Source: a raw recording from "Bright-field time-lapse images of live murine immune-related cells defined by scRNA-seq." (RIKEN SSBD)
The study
The depositors filmed single live mouse cells without labels, then isolated each with an automated cell picker and assigned its type by single-cell RNA sequencing. One set covers three cell lines (T cell, leukemia, hematopoietic progenitor), apparently imaged as a mixture (inferred from the file name); another covers primary blood CD4+ T, CD8+ T and B cells.

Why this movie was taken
It is one of many recordings pairing a cell's appearance over time with its sequencing-defined type, and was not chosen for any event. This cell was assigned to the leukemia line. Greyscale transmitted light, one focal plane, Nikon Ti2-E, 20x objective; brightness is optical contrast and depends on focus, not a reporter. There are 30 frames, 1 min apart, 0 to 29 min. The field is 32 x 32 µm, enlarged fourfold from 100 x 100 px (0.08 µm per pixel as shown), with fixed contrast and no frames dropped or averaged. The crop seems re-centred on the cell in each frame, so travel cannot be measured. No treatment, stimulus or control is recorded; medium, temperature and substrate are unknown.

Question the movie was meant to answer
What do the outline, size and internal texture of this live cell look like over 29 min, and do they change?

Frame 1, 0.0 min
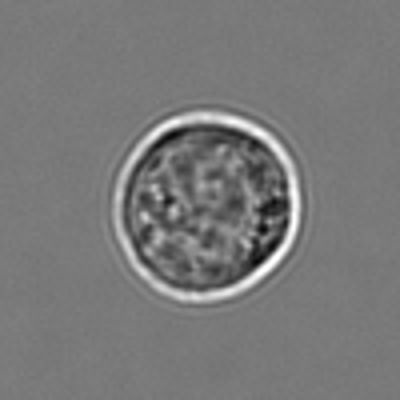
A single mouse leukemia-line cell, non-adherent in shape, is holding itself nearly spherical, as suspended blood cells do when an actomyosin cortex under the plasma membrane pulls evenly against the pressure of the cytoplasm. It measures about 14 µm across, and its smooth margin carries no bleb, ruffle or trailing uropod, so it shows no sign of crawling or of apoptotic breakup. The slightly flattened stretch at the lower right suggests that cortical tension or membrane supply is not perfectly uniform there.

In proliferating leukemic cells generally, a large nucleus fills much of the volume and a thin cytoplasm holds mitochondria, lysosomes, vesicles and lipid droplets. Here the more evenly mottled central region is probably nucleus, though no nuclear envelope can be traced. The small, high-contrast grains gathered at the left and along the right margin are probably organelles, whose refractive index differs from the cytosol; without labels, and with contrast depending on focus, their identity is open.

The unbroken, sharply refracting edge fits an intact membrane and a living cell. With no stimulus recorded, the movie asks how much its cortex and organelles rearrange spontaneously over 29 min, and whether its size holds.

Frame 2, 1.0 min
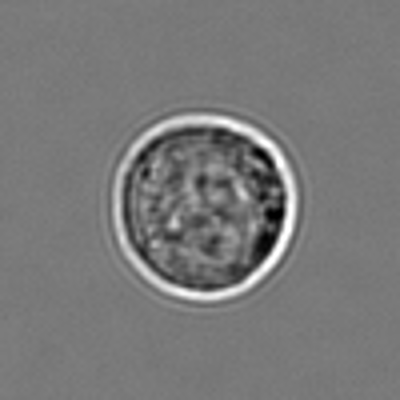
The leukemia cell keeps its overall size and round form while its interior reorganises within a minute, so the cortex is holding a steady shape around mobile contents. The flattened stretch at the lower right has partly rounded out, and a slight new flattening has appeared at the upper right. Cortical tension may be fluctuating locally as actin and myosin turn over, though a small roll of the cell could look the same.

The grains on the left are now fewer and weaker, whereas the high-contrast material along the right margin is stronger and reaches farther toward the upper right. Organelles carried by motors or jostled by the active cytoplasm can travel micrometres in a minute. However, individual grains cannot be matched across this interval, and tilting of an unanchored cell or a focus shift could also exchange them. The persistent right-hand cluster argues against a large in-plane rotation. No bleb or protrusion has formed.

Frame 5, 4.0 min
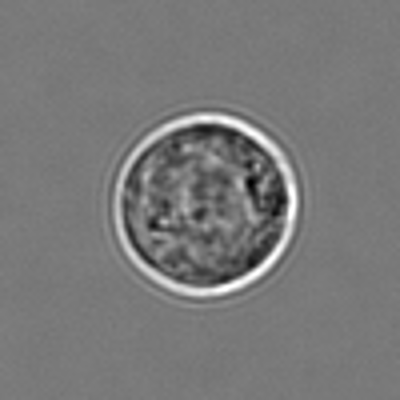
The leukemia cell keeps its size and near-spherical form while small flattened stretches of its edge come and go: lower left at 2 min, lower right at 3 min, upper right at 4 min. Such brief, shifting facets fit local turnover of a contractile actin cortex, though small rolls of an unattached cell could also contribute. None grows into a bleb or leading edge.

The interior looks more organised than any single grain would suggest. The high-contrast material stays in a crescent on the right through every frame, while its grains regroup each minute. By 4 min a smooth, curved border separates it from the mottled centre. That border is probably part of the nuclear edge, with an off-centre nucleus leaving an organelle-rich pocket of cytoplasm, but refocusing could have brought it into view.

Grains also persist at the lower left, strengthening and fading, so the earlier weakening there was fluctuation rather than lasting transfer to the right.

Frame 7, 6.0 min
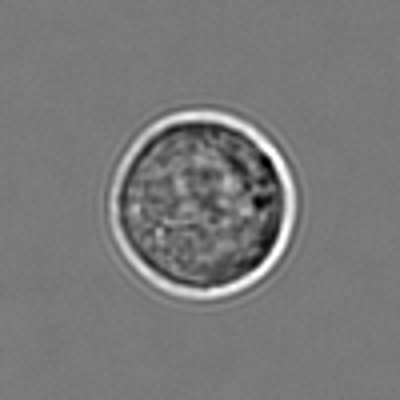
The leukemia cell keeps its organelle-rich pocket on the same side while reshuffling what is inside it, which suggests that the pocket is held in place as its contents move. At 5 min a compact dark body sits at the pocket's inner edge, and a similar one lies slightly nearer the cell margin at 6 min. If it is the same body, it moved less than a micrometre, within reach of motor transport or cytoplasmic jostling. Microtubules around an off-centre centrosome could anchor such a pocket, but that is a guess.

The smooth border facing the pocket is still partly visible at 5 min but broken up by 6 min. A nucleus would not lose its edge that fast without dividing or dying, so a small tilt or focus change is likelier, and the nuclear reading stays tentative. The grains on the opposite side also look finer and weaker.

The cortex becomes slightly faceted at 5 min, then rounds up again, leaving a slight flattening beside the pocket. Cell size holds, with no bleb.

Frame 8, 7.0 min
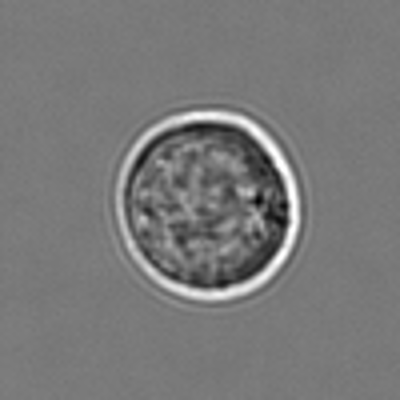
The leukemia cell is now deforming more on its pocket side. The slight flattening seen there at 6 min has lengthened into a markedly flattened stretch about 5 µm long, ending in a blunt corner at the right margin. The whole cell has become slightly oval with it, about 6% longer parallel to this stretch than across it, whereas it was within 2% of round at 6 min. No neighbour presses on it within the field, so locally raised actomyosin tension probably pulled this stretch flat, although a roll of an already uneven cell could also bring it into profile. Projected area changes by only about 1%, which favours reshaping over swelling or shrinkage, and the corner is too shallow to call a bleb or protrusion.

The pocket's darkest material is now concentrated just inside the corner, while the dark patches at the upper and lower ends of the crescent have faded. Cortical deformation may have pushed organelles together, but tilt or refocusing could do the same. A compact body still sits at the inner edge, again within a micrometre of its earlier place. Grains on the opposite side have regained contrast, so their weakening was again temporary.

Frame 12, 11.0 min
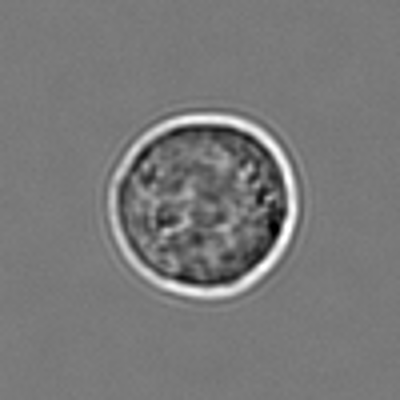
The leukemia cell's cortex keeps reshaping locally and recovering. The straight stretch seen at 7 min has largely rounded out by 8 min, as another flattens at the lower left, and the outline is nearly circular at 9 min. A shallow notch then appears beside the organelle pocket at 10 min and opens into a broader flattening by 11 min, when a blunt corner also forms on the opposite side. The earlier straightening was therefore another transient facet, not the start of progressive deformation. Patchy actomyosin contraction that soon relaxes is a likely cause, though small rolls remain possible. Size holds and no bleb forms.

The darkest pocket material lies lower along the margin at 9 to 10 min and partly returns by 11 min, so organelles probably shift within a maintained pocket. Across the cell, a compact grain cluster stays within about a micrometre from 9 to 11 min, suggesting a second lasting organelle group. A darker central patch at 9 to 10 min could be a nucleolus, but it fades by 11 min, perhaps with tilt or focus.

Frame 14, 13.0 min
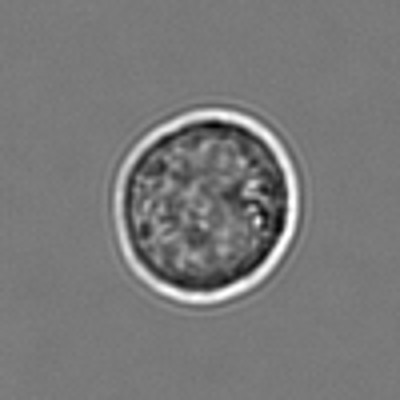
The leukemia cell's cortex now deforms at several places together, so the outline becomes polygonal at 12 min and slightly oval by 13 min. The oval is about 7% longer than wide, with the new axis running roughly along the pocket-side margin. The flattening below the pocket has lasted from 11 to 13 min, and the upper-left stretch is straight in both later frames. These facets outlast most earlier ones, which suggests regional differences in actomyosin tension that relax slowly, though a roll could turn an already oval cell into view. One dimension grows as the other shrinks, so this is probably reshaping at near-constant volume; no bleb forms.

The pocket's strongest grains now lie deeper, a few micrometres inside the margin, and a dark body at their inner edge stays within about half a micrometre from 12 to 13 min. It may mark a nuclear indentation or a dense organelle. Across the cell, the compact cluster has given way to finer, scattered grains, so calling it a second lasting group was premature.

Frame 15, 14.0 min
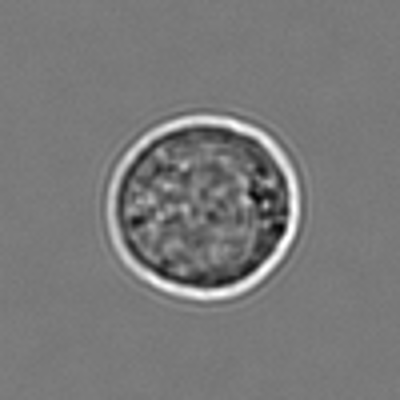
The leukemia cell has reversed its elongation within a minute. It shortened by about 5% along the pocket-side margin and widened by about 5% across it, leaving it about 5% longer along the line through the pocket, while its projected area changed by less than 1%. That trade-off supports reshaping at near-constant volume, probably as actomyosin tension rebalances, though a roll could also alter the profile. The straight stretch below the pocket persists and meets a blunt corner beside it, while a shallow kink appears at the upper right; no bleb forms.

The smooth, curved border facing the pocket is visible again, with finely mottled material inside and dense grains outside. Its return in a similar place strengthens the nuclear-edge reading and suggests that its earlier loss was tilt or focus. The darkest material now lies just outside this border, roughly 2 µm nearer the margin than the dark patch at 13 min. That patch therefore probably was not a stable nuclear indentation; organelle movement or refocusing could explain the change.

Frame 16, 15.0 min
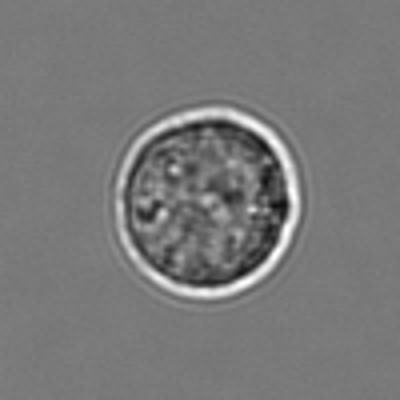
The leukemia cell has switched its elongation back within another minute: it narrowed by about 4% across the pocket and lengthened by about 4% at right angles, while projected area again held within about 1%. Rapid back-and-forth reshaping at near-constant volume fits shifting actomyosin tension better than steady polarisation, although a roll of an uneven cell could mimic it.

The blunt corner beside the pocket has become a low bump a few micrometres wide, with a shallow dent below it, and dark pocket material now reaches its inner edge. Locally weakened cortex or a neighbouring contraction could let cytoplasm push outward there, but the bump is too small to call a bleb.

The presumed nuclear border is again hard to trace. A dark patch lies near the cell centre, about 2 µm inside the previous darkest pocket material, so the 13 min patch may have been a separate body lost from focus at 14 min. Across the cell, a dark body persists beside the margin.

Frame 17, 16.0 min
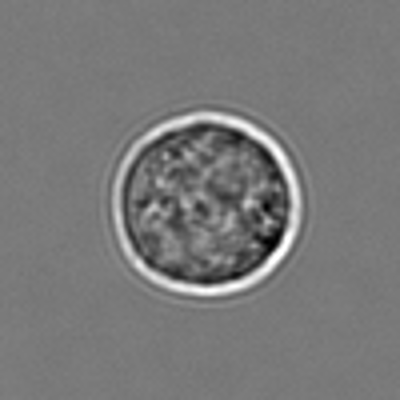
The leukemia cell has absorbed the low bump beside its pocket within a minute, leaving that margin smoothly curved. The bump therefore did not grow into a bleb; renewed cortical tension probably drew it in, though a roll could have moved it out of profile. The cell also widened by about 2% across the pocket and shortened by about 4% at right angles, with projected area within 2%. This third reversal in three minutes strengthens the case for reshaping at near-constant volume over steady polarisation. A blunt corner between two straighter stretches now forms at the top.

The pocket's darkest material has changed place again: a compact body lies about 2 µm inside the margin, and a larger patch sits about 3 µm below the former bump. Its inner contents look disturbed while the pocket stays put. Across the cell, two smaller dark patches replace the single dark body, and the dark patch near the centre has weakened. Organelle regrouping, tilt or refocusing could each explain this, so neither can be treated as a lasting structure.

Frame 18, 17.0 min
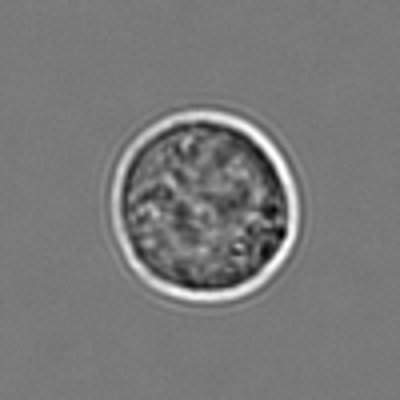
The leukemia cell swings back toward elongation, lengthening by about 4% along its pocket-side margin and narrowing by about 1% across the pocket, so that its long axis now runs obliquely from the upper left to the lower right and is about 4% longer than the short one. This time the two changes do not cancel: projected area rises by about 3%, more than in the preceding reversals. Redistributed cortical tension still explains the shape, but a roll, or slight flattening of the cell against its support, probably contributes, and swelling cannot be inferred from one minute. The blunt corner at the top has smoothed out. Beside the pocket, a flatter upper-right stretch and a shorter one below it now meet in a new blunt corner. Probably actomyosin tightened along both stretches, leaving the corner between them; no bleb forms.

In the pocket, the compact dark body persists within about half a micrometre. The larger patch below it is replaced by two bodies less than 2 µm apart, one against the new corner, so it may have been a cluster that separated or came into better focus. A bright-centred grain farther inward could be a vesicle or lipid droplet. Across the cell, the two dark patches now form a short arc, and the small dark spot near the centre has faded.

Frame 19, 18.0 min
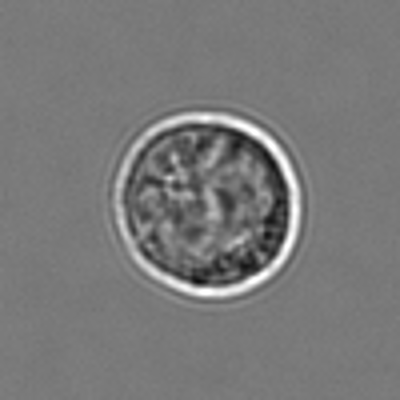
The leukemia cell stays oval instead of rounding up, and its long axis swings toward the lower right. It is now about 5% longer from the upper left to the lower right than across, after shortening by about 3% from top to bottom while its width from side to side barely changed. The blunt corner beside the pocket has smoothed out, which suggests that cortical tension evened out there, while a straighter stretch remains at the lower left; no bleb forms. Projected area falls by about 3%, undoing the rise of the minute before, so both are better read as a passing change of profile than as a change in volume.

The pocket's contents change more. The compact dark bodies at the right margin give way to many small grains in a crescent spanning about a quarter of the circumference, down to the cell's lower edge. Organelles may have dispersed along the cortex. The whole interior pattern also changed, and what resemblance remains fits best with a turn of several degrees toward the lower right, so a slow turn of the cell or its contents, a roll or refocusing probably contributed. The crescent's inner limit again follows a curve around smoother material, supporting the off-centre nucleus reading. Within that region, a dark elongated patch about 2 to 3 µm long could be a nucleolus or nuclear fold, but this is a guess.

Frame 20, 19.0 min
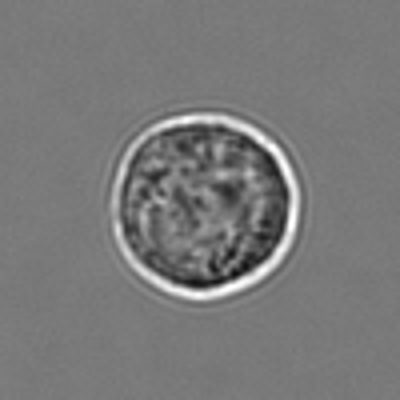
The leukemia cell's cortex has become angular again, without changing overall size. A flattened stretch about 5 µm long now runs beside the lower part of the organelle pocket and ends in a blunt corner at the bottom of the cell, while a smaller kink appears at the upper right. Local actomyosin tightening probably pulled the stretch flat; no bleb forms.

The pocket's even, granular crescent has broken into a few dark clumps and short streaks, some reaching inward across its former smooth border. The contracting cortex may have pushed organelles inward, but refocusing could also regroup them. The dark patch in the presumed nucleus lies within about a micrometre of its earlier place, though it is now broader and less elongated, and a dark streak on the opposite side shifts by roughly half as much. These two landmarks argue against a large roll, but most of the other texture no longer matches, so a smaller tilt or a change of focus is likely. The patch's persistence slightly favours a nucleolus over a fold, but its identity remains a guess.

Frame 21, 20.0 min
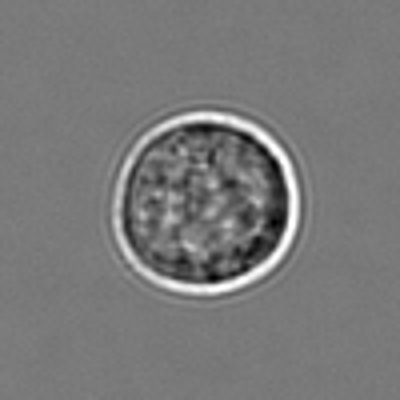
The leukemia cell relaxes part of its angular outline while keeping its size. The blunt corner at the bottom has rounded off and the upper-right kink has softened, while the stretch beside the lower pocket stays slightly flattened. Cortical tension probably evened out, as after earlier facets. The cell shortens by about 2% from top to bottom, within its usual fluctuation, and no bleb forms.

The organelle pocket has drawn back toward the margin. The streaks that reached inward are gone, and dark clumps now lie in a crescent along the right and lower edge, with part of a smooth curved border inside it. This supports an off-centre nucleus with organelles regrouping around it, though refocusing could restore the border too.

The dark patch in the presumed nucleus remains within about 0.6 µm but is smaller, and another appears about 2 to 3 µm away. A nucleolus would not normally shrink this fast, so focus or tilt probably changed, and that identification weakens.

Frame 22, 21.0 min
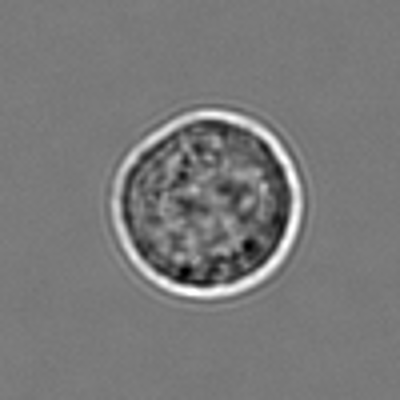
The leukemia cell's cortex has shifted its flattening to the opposite side within a minute. The margin beside the lower pocket has rounded out, while the upper left has pulled into a straight, perhaps slightly dented stretch about 5 to 6 µm long, with a shorter facet at the upper right. Local actomyosin tightening is the likely cause. The cell is about 2 to 3% larger in both directions, but the new flattening offsets some of this, so swelling is not established. No bleb forms.

In the pocket, dark material at the right margin has faded, and two compact bodies stand out along the lower edge. Both lie close to earlier patches, so organelles may have condensed in place or come into focus. A short chain of dark grains also appears inside the new flat stretch.

The dark patch in the presumed nucleus stays within about 0.5 µm and is broader again. Its recovery supports focus or tilt as the cause of its shrinkage, keeps a nucleolus possible, and argues against a large roll.

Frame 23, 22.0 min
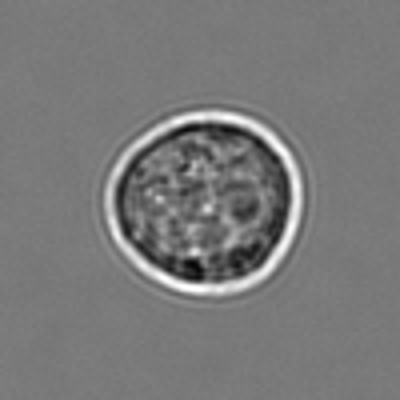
The leukemia cell has changed from nearly circular to clearly oval within a minute. It widens by about 4% along a line roughly parallel to the pocket-side margin, which now lies along its lower edge, and shortens by about 3% at right angles, on the line through the pocket. That leaves it about 8% longer than wide. Projected area rises by only about 2%, so this again looks like reshaping at near-constant volume, not swelling. The straight upper-left stretch bows slightly outward while a new flattened one, about 5 µm long, forms at the lower left; between them the margin bulges into a blunt end. Cytoplasm probably moved there as actomyosin tightened on either side, though a roll is possible. No bleb forms.

Two dark organelle groups stay along the lower edge but broaden. Within the presumed nucleus, the darker material nearer the right margin now forms a rounded body about 3 µm across with a paler rim, possibly a nucleolus or a vacuole. Small bright grains also appear, perhaps vesicles or lipid droplets, but the thicker dark rim under the membrane suggests focus shifted too, so new organelles cannot be inferred.

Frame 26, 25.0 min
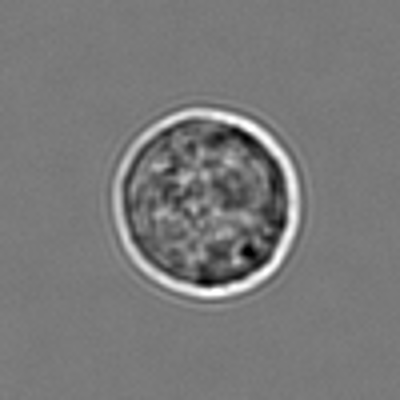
The leukemia cell's oval shape comes and goes over two minutes and then largely disappears in one. At 23 min the oval has relaxed to about 3% longer than wide, with a flattened stretch beside the lower pocket. By 24 min the cell is about 9% longer than wide, its most elongated form so far, and the margin directly below the pocket has flattened; the long axis lies roughly parallel to that margin. By 25 min it has narrowed by about 5% along this axis and lengthened by about 5% through the pocket, leaving it nearly round, with projected area only about 1% smaller. Actomyosin tension probably redistributed at near-constant volume, pressing the pocket side flat and then releasing it, though a roll could contribute. A slightly flattened upper-right stretch now leads to a blunt corner at the top; no bleb forms.

The two organelle groups along the lower edge persist to 24 min. Then one gives way to a compact dark body about 2 µm inside the margin, and the other thins against the cortex, through clustering or refocusing.

The rounded, pale-rimmed body seen at 22 min breaks into small spots, then a diffuse patch nearby, so a stable vacuole is unlikely and a nucleolus remains unproven.

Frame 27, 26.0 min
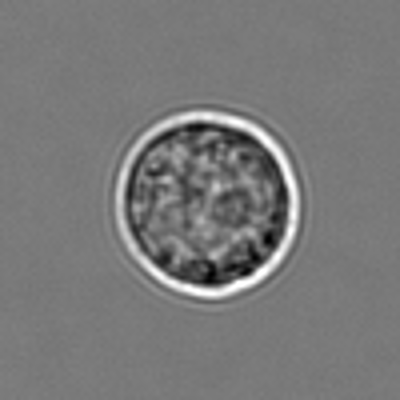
The leukemia cell's cortex relaxes at the top while it puckers next to the lower organelle pocket. The blunt top corner has rounded off, and a small notch now marks the lower margin where a flattened stretch begins, leaving a blunt corner at the bottom. Actomyosin probably tightened there locally, though a roll could bring the notch into profile. The cell stays nearly round, only about 3% longer one way than the other. Both diameters fall by about 1% and projected area by nearly 3%, within its usual fluctuation, so no shrinkage is established; no bleb forms.

The organelle-rich crescent is pronounced again: several dark clumps line the lower and lower-right cortex, where one compact body dominated at 25 min. One clump lies within about 0.5 µm of that body and another about 2 µm away. A cluster may have separated, but refocusing could reveal the same organelles. Smoother material inside the crescent fits an off-centre nucleus.

Within that region, the diffuse patch is again a rounded body about 3 µm across, lying about 1.5 µm nearer the lower pocket. Its return keeps a nucleolus possible and suggests that its earlier breakup was partly focus or tilt.

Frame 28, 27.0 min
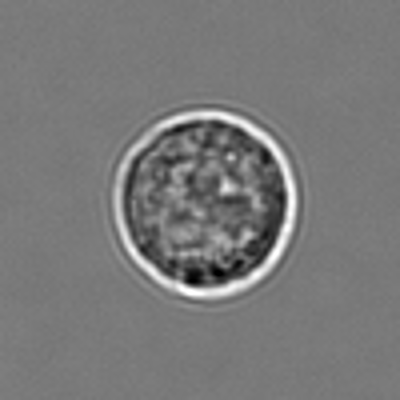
The leukemia cell's cortex is puckering at a second point, so the bottom of the cell now forms a low bulge about 4 to 5 µm wide between the softened notch seen at 26 min and a new kink on its other side. Actomyosin probably tightened at both flanks and let cytoplasm bow outward between them, though a roll could bring this profile into view. Dense organelles lie directly behind the bulge, unlike a fresh bleb, which generally starts as clear cytoplasm. The upper left has also dented slightly over about 4 µm. Both diameters hold within about 1 to 2%, so size and elongation persist.

In the pocket, dark material has faded along the lower-right margin and now forms two or three compact clumps at the bottom, through regrouping or refocusing.

The rounded body in the presumed nucleus gives way to a dark bar about 2 µm long beneath a bright patch, while a compact bright grain, perhaps a vesicle or lipid droplet, appears farther up. Such paired bright and dark contrast can come from focus, so the nucleolus reading weakens again.

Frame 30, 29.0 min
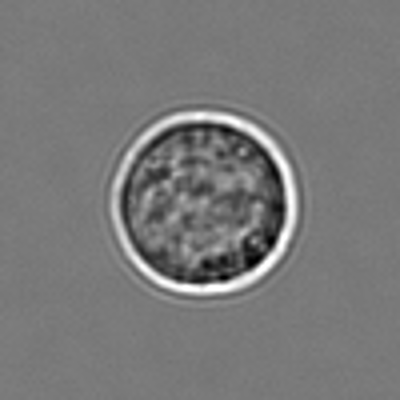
The leukemia cell's cortex evens out and ends the movie nearly circular. The upper-left dent smooths and the bottom bulge shrinks by 28 min, and the bulge is gone by 29, so it did not grow into a bleb. The cell shortens by about 3% from top to bottom and widens by 1 to 2%, with projected area within about 2%. Restored uniform actomyosin tension is the likely cause, though a roll could contribute.

The pocket's clumps spread along the lower margin, then regroup as a lower-right cluster around a bright grain and a shorter chain at the bottom. This grain and another at the upper right have bright centres and dark surrounds, suggesting vesicles or lipid droplets, but focus prevents identification. A diffuse dark patch persists in the presumed nucleus.

Over 29 min the cell held its size while its cortex fluctuated reversibly, without visible division or death. The pocket persisted but moved from the right toward the lower right, so "stays put" applies only over minutes; slow rotation or organelle drift could explain this.

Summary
This leukemia cell behaves like a suspended blood cell, probably held round by a contractile actomyosin cortex acting against cytoplasmic pressure, as shown for suspended fibroblasts [PMC4275901]. It stayed near-spherical, about 14 µm across, for 29 min, while facets, corners and notches formed and mostly relaxed within 1 to 3 min. Its longer axis switched direction in successive frames from 13 to 16 min and then swung to an oblique line by 17 to 18 min. It was most oval at 22 and 24 min, 8 to 9% longer than wide, and nearly round by 25 min. Projected area held within about 2% in most of these changes, which suggests reshaping more than volume change; the 3% rise and fall at 17 and 18 min is the exception. Low bulges at 15 and 27 min were resorbed.

High-contrast grains, probably organelles, kept to one side in a crescent, and their pattern changed every minute. An intermittently visible smooth border inside the crescent suggests an off-centre nucleus, though this is unproven. The crescent lay on the right until about 17 min, reached the lower edge at 18 min, and lay along the lower and lower-right margin from 21 to 29 min. The cell showed no crawling shape, division or death.

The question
The movie answers partly: clearly for outline, approximately for size, weakly for texture. The outline is nearly circular but fluctuates reversibly, as the flattened upper-left margin at 21 min and the round profile at 29 min show. These fluctuations are about two to three times those of a round T-line cell filmed in the same set, so they are unlikely to be measurement noise alone. Size holds within a few percent; projected area is roughly 4% smaller at 29 than at 0 min, similar to fluctuations in between, so no volume trend is established. Texture is mottled, with a persistent but shifting dark, granular crescent (0, 11, 17, 21, 29 min). Its fine pattern changes every minute, but one focal plane cannot separate organelle movement from tilt or refocusing. Roundness is not typical of every cell of this line: other leukemia-line recordings in the set show elongated cells with a narrow extension, and one round cell with passing blunt protrusions.

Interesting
1. The long axis flips between frames at nearly constant area. Cortical tension may be shifting between regions: in suspended fibroblasts, myosin II deforms the round cell at 0.1 to 10 Hz [PMC4275901], far faster than one frame a minute. The shape change is fairly certain, but its true rhythm cannot be read at this sampling, its cause is open, and rolling could mimic it. Image every second or faster in 3D with myosin and membrane markers, with and without blebbistatin.

2. The organelle crescent shifts by roughly 50° around the cell, mostly between 17 and 21 min. The rest of the interior weakly matches a turn in the same direction each minute from 11 to 18 min, which adds up to a similar angle and slightly favours a slow turn of the cell or its contents over organelles sliding around a still nucleus. The crescent's shift is moderately certain; the turn is not, because the texture changes so fast. In resting lymphocytes the centrosome is tethered to the nucleus [PMC4802043], so organelles, centrosome and nucleus could turn together. Label nucleus, centrosome, mitochondria and a cell-surface spot, then test nocodazole.

3. Low bulges at 15 and 27 min vanish within one to two minutes, with dense material near or behind them. They may be cortical outpushings stopped before detaching as blebs. Blebs can grow in about 10 to 20 s and retract over minutes as the cortex re-forms [PMC5709380], so a small, quickly retracted one could be missed between frames. Confidence is low, since rolling could alter the profile. Film actin and membrane together every few seconds and check whether membrane separates from cortex.

